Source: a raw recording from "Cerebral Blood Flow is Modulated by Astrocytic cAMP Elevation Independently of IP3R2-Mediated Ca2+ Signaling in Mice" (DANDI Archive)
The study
The authors ask whether a rise in cAMP in mouse cortical astrocytes changes blood vessel diameter, and whether that needs calcium release through the IP3 receptor type 2. bPAC, a bacterial enzyme that makes cAMP under blue light, is expressed in astrocytes by AAV.

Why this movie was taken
It is one of many recordings of astrocyte cAMP, astrocyte calcium or labelled plasma, with control mice, IP3R2 knockouts, startle and whisker stimulation as comparisons; it was not chosen for what it shows. A male bPAC mouse, 10 weeks, under ketamine-xylazine, is filmed from above over somatosensory cortex with a one-photon macroscope. Left: fluorescence of a red astrocytic calcium indicator (brighter when calcium rises; vessels dark; single cells not resolved). Right: smoothed change from the first 14 s (mid-grey none, white brighter, black dimmer; range ±26.8%). Blue light is on from 14.2 to 15.2 s; an even flash then is light leaking into the camera. The clip, an excerpt of a longer recording, runs 0 to 89.4 s in 150 frames, each averaging 3 raw frames (about 0.6 s per frame). Blood volume, movement and bleaching also alter brightness; motion and bleaching are uncorrected. Scale not recorded.

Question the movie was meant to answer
Does the astrocyte calcium signal change after a 1 s blue-light pulse in a bPAC mouse, and if so when, where and in which direction?

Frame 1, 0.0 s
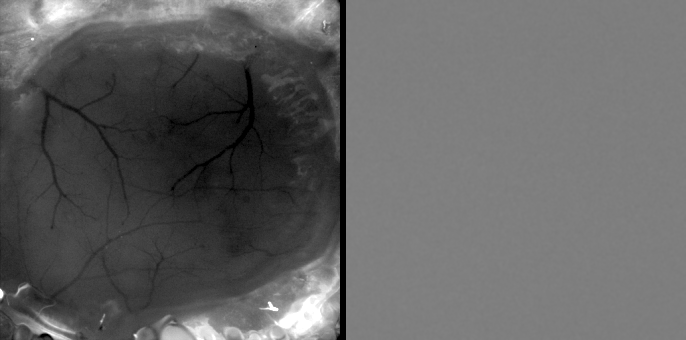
Astrocytes tile the mouse somatosensory cortex, and their endfeet wrap its blood vessels, so they can sense neuromodulators and signal to both neurons and vessel walls. In other work, much of their large cytosolic calcium rise comes from the endoplasmic reticulum through IP3 receptor type 2, usually downstream of Gq-coupled receptors, while cAMP is made by a separate, Gs-coupled route. Here bPAC lets blue light raise cAMP inside the astrocytes directly, bypassing receptors, and the red indicator asks whether calcium follows. Whether cAMP recruits calcium, and whether any vessel response depends on it, is the open question.

At this moment the astrocytes are unstimulated, about 14 s before the pulse, in an anaesthetised animal; ketamine-xylazine is known to suppress spontaneous astrocyte calcium activity. The change map is almost uniformly neutral, so calcium sits at its baseline level with no hot spot or wave. The pooled indicator glow comes from many unresolved cells and is uneven, weaker around one large vessel tree, probably through differing expression or absorption by blood. Surface vessels branch and taper as dark silhouettes because haemoglobin absorbs light and they carry no indicator. The bright rim outside the cortex is probably bone or cement autofluorescence rather than astrocyte calcium.

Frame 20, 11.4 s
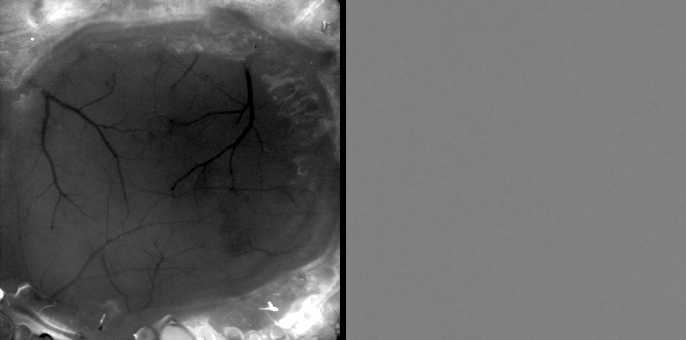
The astrocyte population stays at rest through these 11 s: averaged over any large patch of cortex, pooled calcium stays within about half a percent of its own mean, with no trend and no patch that departs from the rest. The map is referenced to this same period, so it shows that calcium is steady, not whether its absolute level is high or low. A regional change of even one percent would have stood out, but brief events in single cells or processes would still be lost in the pooled signal.

Such quiet probably reflects little noradrenergic drive to the astrocytes' Gq-coupled receptors under ketamine-xylazine. The surface vessels also keep their calibre and branching and the tissue does not move, so neither is distorting the signal, and no bleaching is measurable over this stretch. The light exciting the red indicator therefore does not visibly set off a calcium response by itself. This gives a stable baseline for the blue pulse, due in about 3 s.

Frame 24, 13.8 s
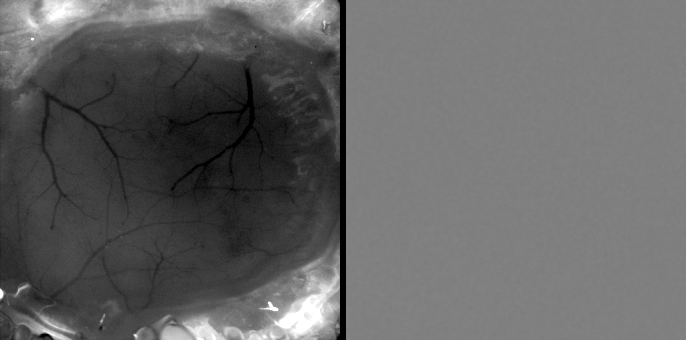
The astrocytes are still at rest in the last moment before the blue pulse: across these 2.4 s the change map stays neutral over the whole cortex, with no local rise, dimming or spreading wave beyond the flicker between neighbouring frames. The surface vessels also hold their visible course and calibre, so blood volume and tissue position are not shifting the signal noticeably.

This tells us that no large spontaneous calcium event is already under way as stimulation begins, so a later change would not simply continue one. bPAC has some dark activity in other work, so resting cAMP in these cells may be slightly raised; if so, that tonic level is not driving any visible calcium change here, though a steady offset would be hidden by the baseline reference. The pulse is about 0.4 s away, and the first brightening during it should be read as light leak, not calcium.

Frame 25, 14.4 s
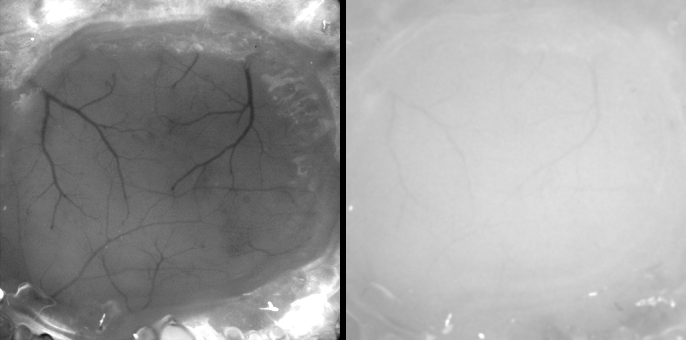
Blue light now reaches the cortex, and bPAC in the astrocytes is presumably starting to convert ATP into cAMP, though nothing here reports cAMP itself. The calcium response cannot be read yet: the whole field jumps at once, by very roughly 15 to 20% over the cortex, in a single 0.6 s step. The bone or cement and debris outside the cortex brighten too, where astrocytes cannot explain it, so this is mainly light leaking into the camera. The vessels gain less than the tissue around them, probably because haemoglobin absorbs blue light strongly; their calibre does not visibly change.

A small calcium rise beneath the flash cannot be excluded, but a synchronous, front-free onset is unlike calcium release spreading through astrocytes. In other work bPAC stays active for many seconds after light ends, so cAMP could keep accumulating; the real test is what remains once the pulse stops at 15.2 s.

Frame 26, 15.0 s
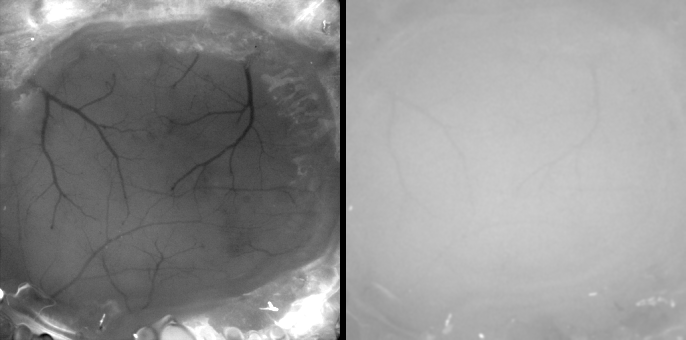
The astrocytes have probably just begun to raise calcium as the blue pulse ends, by roughly 2 to 3 points over much of the cortex, with the leaked light still on top. The field dims in this 0.6 s step, because the pulse ends at 15.2 s and lights only part of the averaged frame. Bone or cement beyond the cortex, which has no astrocytes, keeps about two-thirds of its flash. The strongly expressing cortex keeps more, about 13 of 16%, and the excess over two-thirds is the likely early calcium. It is smaller, about 1 point, around the large, dim vessel tree.

The estimate rests on leaked light fading alike over bone and brain, so it is a hint, not proof. It would mean that calcium follows within about a second of bPAC switching on, while cAMP is presumably still accumulating. The faint vessel imprint weakens with the rest of the field, as expected if it mostly reflects blood absorbing the leaked light, and the surface vessels keep their visible calibre. No wave starts. The first fully dark frames will show whether any signal outlasts the light.

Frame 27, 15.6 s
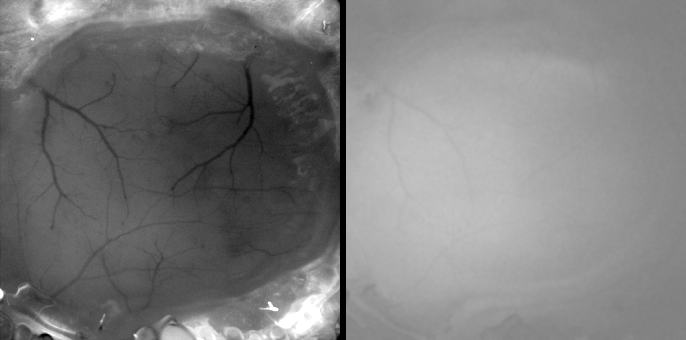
The astrocytes now hold a calcium rise that outlasts the blue light, about 1.4 s after pulse onset. Bone or cement beyond the cortex falls to a few percent or less as the leak ends, whereas the responding side and the centre of the cortex keep about 11%, and cortex around the large, dim vessel tree holds a weaker but real 4 to 8%. The rise fades gradually at the margins and no sharp moving front is visible, so many cells probably rose together, as expected if bPAC makes cAMP in all of them at once.

The weak side may express less indicator or bPAC, or receive less blue light. Vessels on the responding side stay as darker lines, since blood carries no indicator, without visible calibre change. Some red calcium indicators brighten directly under blue light; for R-GECO1 that state decays with a half-life under 1 s (PMC3586699). In a control mouse of this study a 3 s pulse left less than 1% once the light was off, so photoactivation is unlikely to explain a rise this large, although the two animals may differ in indicator expression. IP3R2 dependence is untested here.

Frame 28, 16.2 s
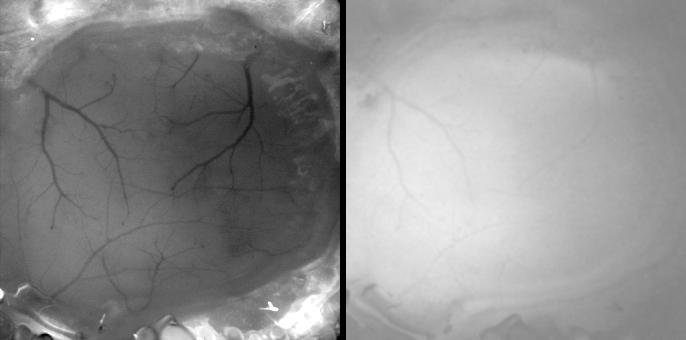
The astrocytes are now raising calcium strongly with the blue light already off: across the responding side of the cortex the signal climbs in 0.6 s from about 11% to about 18% above baseline, and above 21% where it is strongest. Leaked light or direct photoactivation of the indicator should fade or plateau after 15.2 s, so continued growth favours a real calcium response. The cells brighten over the whole exposed cortex at once, without a sharp front.

The side around the large, dim vessel tree rises too, from about 5% to 9%, so its astrocytes are participating at lower amplitude. The smaller gain outside the cortex is probably scattered glow.

The delay of about 2 s fits cAMP building up and then recruiting calcium. Gs-coupled receptors are generally reported not to raise astrocyte calcium in other work (PMC10083367), so cAMP made this way may reach calcium by a less usual route, perhaps Epac acting on phospholipase C as proposed for cultured astrocytes (PMC4169180), or PKA. Neither the pathway nor the IP3R2 requirement is shown. Vessels stand out more sharply because blood lacks indicator; their calibre does not visibly change.

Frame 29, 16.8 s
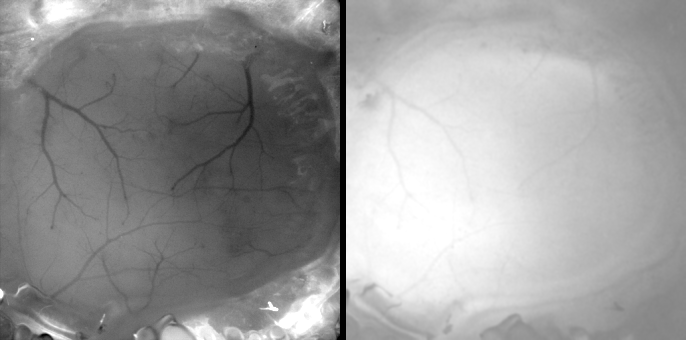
The astrocytes keep raising calcium 1.6 s after the light ended, and the response now fills nearly the whole exposed cortex. The responding side climbs from about 18% to 23% above baseline, and its strongest region reaches the top of the display range, so the true peak there may be hidden. The gain is smaller than in the previous step even in cortex well below that ceiling, suggesting that calcium entry or release is beginning to be balanced by pumping back into stores and out of the cells.

The side around the large, dim vessel tree reaches only about 10 to 15%, roughly half as much, while following a similar course. The slowing is clearest in the centre of the exposed cortex, whereas the edges all round are still gaining proportionally more. This fits cells responding in parallel to their own cAMP, with more blue light or faster cAMP in the centre, though slow spread outward is not excluded. Vessels keep their visible calibre, and a loss of absorbing blood is unlikely to explain so large and rapid a brightening. Whether IP3R2 stores supply the calcium remains untested here.

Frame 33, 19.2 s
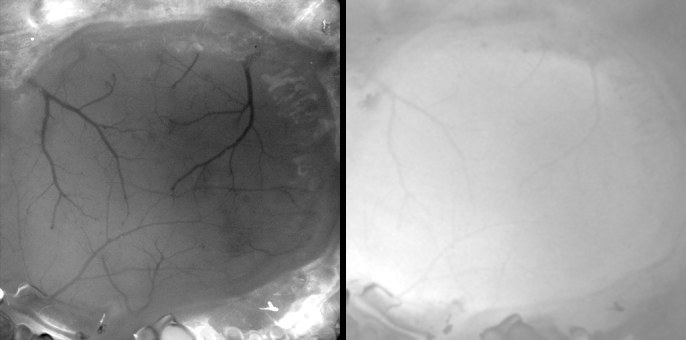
The astrocytes pass their calcium peak about 3 s after the pulse began and start to recover. The strongest response peaks near 17.4 s at roughly 29 to 30% above baseline, just beyond the map's ceiling; by 19.2 s the responding side averages about 19%, and the dim side about 11%, down only slightly from its 12% peak. The decline is slower than the rise, as expected if SERCA and plasma-membrane pumps now outpace release or entry, although the indicator's own unbinding of calcium also shapes it.

The cortex does not act fully in step: its centre had reached about half its peak by 15.6 s and crests at 17.4 s, while the edges lagged, cresting between 17.4 and 18.6 s, and have lost proportionally less by now. The margin farthest from the dim vessel tree, where amplitude is also high, therefore stays brightest. Such an order, centre before rim on all sides, probably reflects a blue beam strongest in the middle, so that cAMP builds faster there, but slow outward spread between cells is possible. Surface vessels keep their width, so vessel dilation does not explain the dimming, though capillary blood could add to it. bPAC may still be making cAMP, so falling calcium need not mean falling cAMP.

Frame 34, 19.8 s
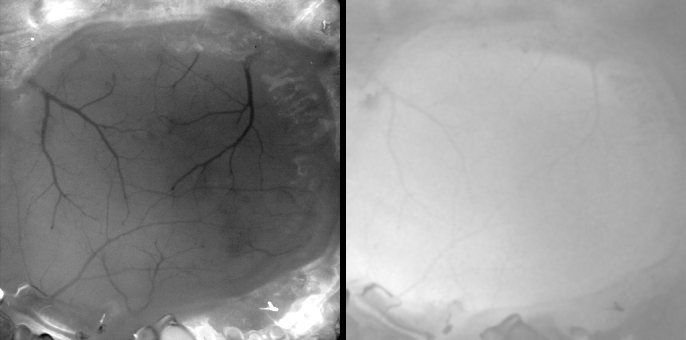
The astrocytes keep clearing calcium about 5.6 s after the pulse began. On the strongly responding side the signal loses perhaps 2 to 3 points in 0.6 s, to very roughly 15 to 18% above baseline. Cortex around the large, dim vessel tree falls less, so the two sides now look more alike. Larger losses where calcium rose higher fit pumps that work faster at higher calcium, though the dim side may also have peaked later or still have more release or entry.

The far margin remains the highest region, but it is dimming too and the bright zone is shrinking back toward the edge. No front moves into the dim side, so this looks like local recovery in parallel, without evidence of a travelling wave. Vessel outlines in the change map fade as the surrounding glow falls, while visible surface calibre holds. A rise in capillary blood could still add to the dimming.

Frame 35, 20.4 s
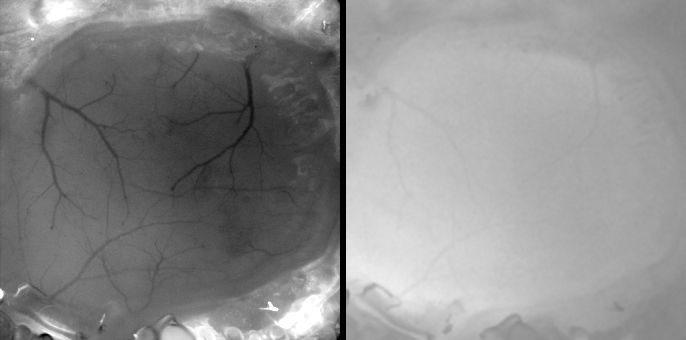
The astrocytes continue to bring calcium down about 6 s after the pulse began, at much the same pace as in the previous step. Much of the responding side loses another 2 to 3 points, reaching very roughly 12 to 15% above baseline, while the far margin stays highest, perhaps near 20%, as it dims. The centre and that brighter cortex fall by similar amounts, which weakens my idea that higher calcium alone makes clearance faster; release or entry may be lasting longer at the margin, or its cells simply started from a higher peak.

Cortex around the large, dim vessel tree falls less, and no front enters it, so recovery still looks parallel rather than passed from cell to cell. Vessel imprints weaken with the surrounding tissue signal, without widening dark borders that would suggest clear surface dilation. Calcium remains well above rest, so a 1 s pulse has produced a response lasting many seconds.

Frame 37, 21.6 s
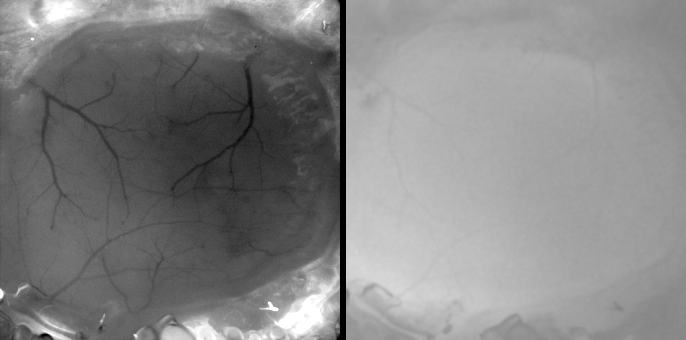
The astrocytes have now given back roughly half of their calcium rise, 7.4 s after pulse onset. Over these 1.2 s the responding side falls smoothly to about 11% above baseline and the dim side to between 6 and 7%, with no plateau or second rise. The centre of the cortex crossed its half-way point first, near 20.8 s, and the edges about a second later, so the order of the rise is kept in the recovery. If bPAC is still making cAMP, as its slow shut-off in other work suggests (time constant about 10 s, PMC8522238), that cAMP is no longer holding calcium at its peak; release may be desensitising or stores partly depleted, though neither is measured here.

Astrocytes at the far margin still hold the most calcium, near 16%, but they lose somewhat more than the centre. That fits clearance roughly in proportion to the remaining rise, and partly restores the idea I weakened at 20.4 s. The high zone fades in place rather than moving. Surface vessels keep their calibre, although increased capillary blood could still contribute to the dimming.

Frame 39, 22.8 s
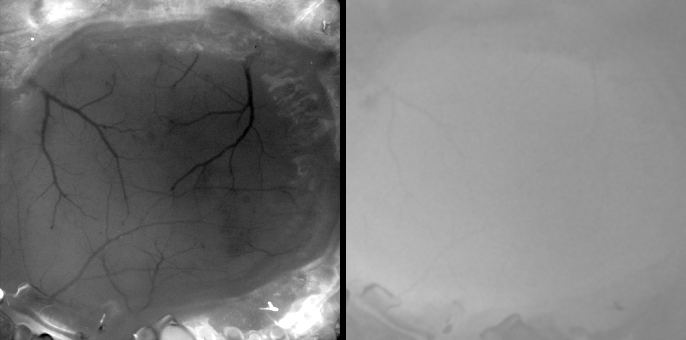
The astrocytes keep lowering calcium 8.6 s after the pulse began, and only about a third of the peak rise now remains over much of the cortex. In 1.2 s the responding side drops from about 11% to 8% above baseline and the far margin from about 16% to 12%, while the dim side loses less, reaching between 4 and 5%. The regional differences are therefore shrinking along with the response itself, as expected if all regions are returning toward the same resting level. The margin's slower recovery comes from both its higher starting point and its later peak.

The decline has not clearly slowed as calcium gets lower, whereas simple pumping toward rest should tail off. Release or entry may still be shutting down, or growing capillary blood volume may be adding absorption; this signal cannot separate them. Surface vessels keep their visible calibre, and no second rise appears. If dimming passes below baseline, blood or bleaching would become stronger suspects.

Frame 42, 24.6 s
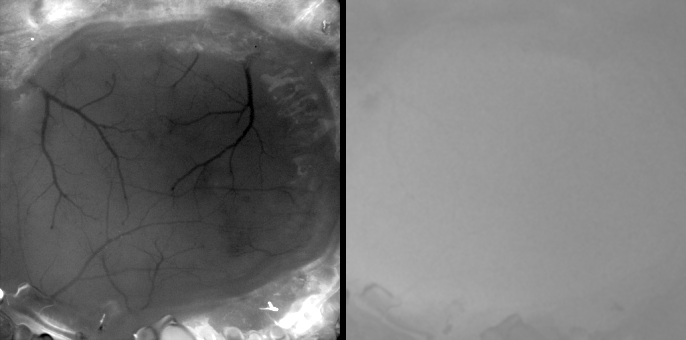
The astrocytes are now in the slow tail of recovery, 10.4 s after the pulse began. Over 1.8 s the responding side eases from about 8% to 6 or 7% above baseline and the far margin from about 12% to 9%, while the dim side ends near 3%. The slope is less than half what it was in the previous interval, so the tailing-off I found missing at 22.8 s is now appearing. It fits pumps working against a shrinking calcium excess, and leaves less need to invoke growing blood absorption.

The regions are converging without a front or second rise. Vessel imprints are now only faint in the change map, as expected once the surrounding astrocyte signal nears rest, and surface calibre is unchanged. Most of the response is therefore transient even if bPAC's cAMP persists. Whether the remainder settles at baseline, holds slightly above it or undershoots is still open.

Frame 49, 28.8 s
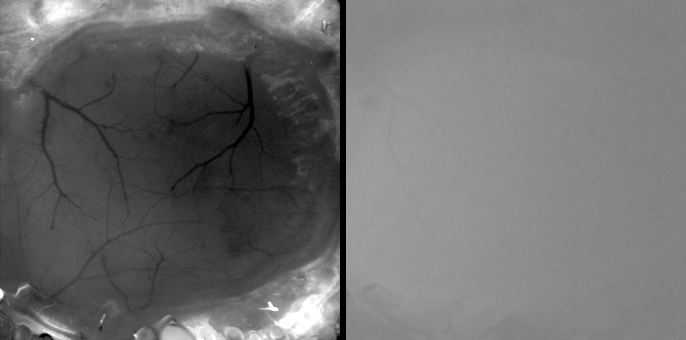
The astrocytes bring calcium most of the way back to rest by 14.6 s after pulse onset, in a slow, smooth tail. Over 4.2 s the responding side eases from 6 or 7% to about 4% above baseline, and the side around the large, dim vessel tree nears 1%. No second rise or travelling front appears, as expected if pumps are removing a small excess while any cAMP still being made no longer sustains strong release. A gentle gradient between the sides persists, so the remaining signal still follows the original response pattern.

One vessel tree on the responding side stays as faint dark lines in the change map, hardly changed in strength across this interval. Blood carries no indicator, so a vessel shows less of the remaining rise than the tissue beside it, and no dilation is needed to explain the lines. The widths of this tree's larger branches hold to within about 2%, and a 5% change would have been detectable. The calcium transient is therefore not followed so far by a clear calibre change in these surface vessels; deeper arterioles and capillaries are not resolved.

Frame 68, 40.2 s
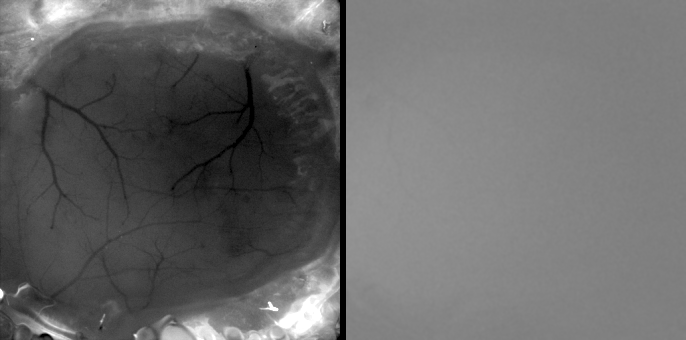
The astrocytes approach resting calcium, losing about two more points over these 11.4 s. By 26 s after pulse onset, the responding side sits at roughly 2 to 3% above baseline and cortex around the large, dim vessel tree at 0 to 1%. Recovery has therefore slowed to the decline of a small residue that still follows the original response gradient. Low-level release under lingering cAMP could maintain it; bleaching alone would push the signal down, and photoactivation of the kind described for R-GECO1 would have gone within seconds (PMC3586699). No second rise, wave or clear undershoot appears, so any cAMP that remains is not restarting a large response.

The vessel tree's faint imprint and the outlines of bone or cement beyond the cortex weaken together as the tissue signal falls. Both lack indicator, so both stand out only while the surrounding tissue is brighter than at rest. No tissue shift is measurable, and the vessels keep their width, so neither movement nor the dilation I considered is needed.

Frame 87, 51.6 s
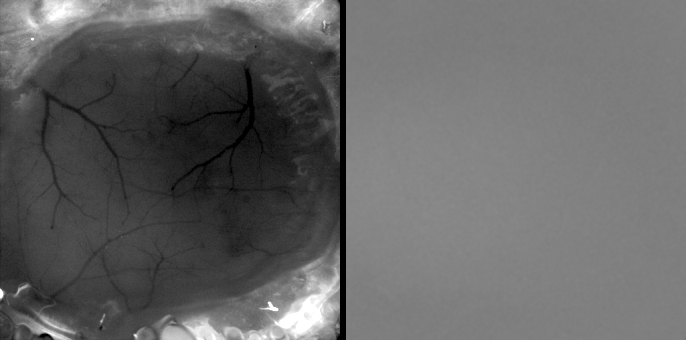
The astrocytes let go of most of the small calcium residue they still held: by 37 s after pulse onset, the responding side has slipped from about 2.4% to 1% above baseline, and cortex around the large, dim vessel tree sits at about zero. The slow, even loss argues against a stable new calcium set point. It would fit fading low-level release as phosphodiesterases clear the remaining cAMP, but slow drift contributes too: a control mouse without any response drifts down by about half a point per 10 s. The responding side falls faster than that, about 1.3 points per 10 s, so part of the loss is probably a fading residue.

No second rise, local event or wave appears, so the 1 s pulse produced one calcium transient with no visible repeat so far. The responding vessel tree's imprint keeps fading with the tissue signal around it, and its larger branches keep their width to within about 2%, so no surface dilation accompanies the recovery. Capillary changes would still escape this view.

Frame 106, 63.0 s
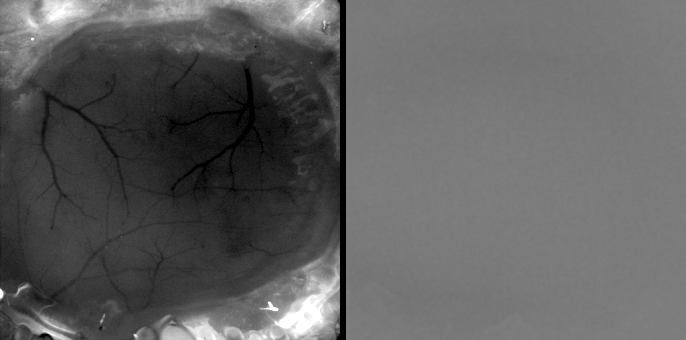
The astrocyte signal has now crossed its pre-pulse level, some 49 s after pulse onset. Over these 11.4 s the responding side slides about two points, from roughly 1% above to 1% below baseline, while cortex around the large, dim vessel tree loses about one. The gradient between them has nearly gone, so the response leaves no obvious lasting regional trace.

The dimming is now about 1% across the whole cortex and nearly 2% along some margins, and it includes bone or cement. Because it is so broad, bleaching or drifting illumination explains much of it better than astrocytes emptying their calcium below rest. A control mouse that showed no response had drifted down by a similar 1 to 2% at this point. The same drift probably contributed to the slow loss I linked partly to cAMP clearance at 51.6 s, and it could conceal a small remaining calcium elevation.

No second rise or wave appears and the surface vessels keep their visible calibre. Whether cAMP has also returned to rest cannot be told from calcium.

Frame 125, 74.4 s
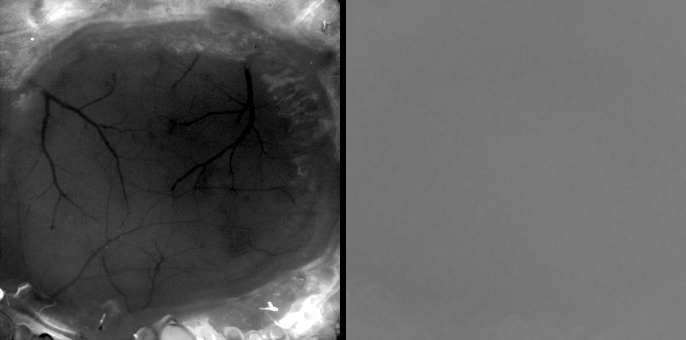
The astrocytes stay quiet to 60 s after pulse onset, with no second calcium rise, local event or wave. The formerly responding side does keep sliding, losing about another point over these 11.4 s to sit roughly 2% below its pre-pulse level, while cortex around the large, dim vessel tree holds near 1% below. The response gradient has therefore faintly reversed.

A slight undershoot is possible, for instance if pumps stay active while stores refill, but so small and gradual a loss fits ongoing indicator bleaching at least as well. Bleaching could be stronger where indicator makes up more of the glow or illumination is brighter. A control mouse without a response drifts down at a similar pace, which favours drift, and a small rise in capillary blood cannot be excluded. The surface vessels that can be measured keep their calibre. The absence of a repeat suggests that any cAMP still present is not enough to trigger another visible calcium transient.

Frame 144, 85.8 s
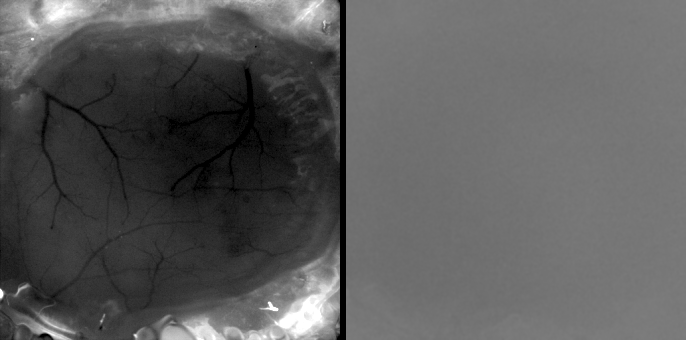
The astrocytes show no second calcium rise, local event or wave by about 72 s after pulse onset, so within this clip a 1 s pulse has produced one broad transient. The formerly responding side keeps sliding smoothly, to roughly 3% below its pre-pulse level. Cortex around the large, dim vessel tree reaches about 2% below, so the reversed gradient persists.

A pump-driven undershoot should eventually turn back toward rest, and none of that is visible; a control mouse with no calcium response also ends several percent below its baseline. Bleaching or drift therefore remains the likelier cause. Yet the responding side has lost about 1.2 points per 10 s since 40 s, roughly twice the rate around the dim vessel tree, and nothing fell before the pulse. Some of its slide may be a calcium residue fading slowly under the drift, or drift may have quickened where indicator is brighter. Slow growth in capillary blood is also possible, though the measurable surface vessels keep their width.

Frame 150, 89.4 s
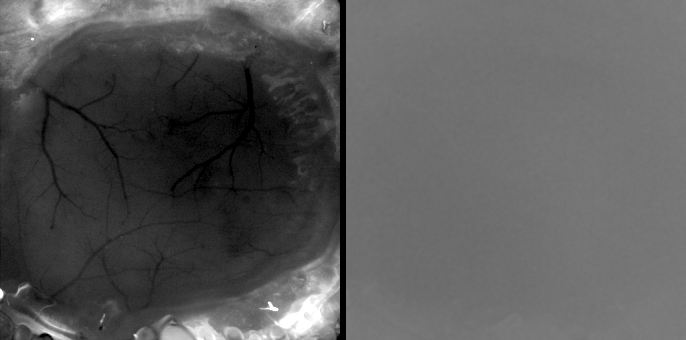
The astrocytes show no new activity over these last 3.6 s: no calcium rise, local event or wave appears by 75 s after pulse onset. The formerly responding side slips about another half point, to between 3 and 4% below its pre-pulse level, and cortex around the large, dim vessel tree lies near 2% below. The slide is therefore not visibly levelling off, so bleaching or drift, a fading residue and blood volume remain unresolved.

Over the whole clip, the astrocytes answered a 1 s pulse with one broad calcium increase that kept growing after the light ended, peaked about 3 s after onset, fell by half by about 7 s and had lost some four-fifths by 15 s. It was strongest away from the large, dim vessel tree. It rose and fell first in the centre of the exposed cortex and up to about a second later at its edges, without a sharp front. This fits cAMP recruiting calcium in many cells in parallel, but cAMP was not measured and IP3R2 was not tested. A control mouse given a longer blue pulse showed no such rise, which argues against a light artefact. The larger surface vessels on the responding side kept their width to within about 2%.

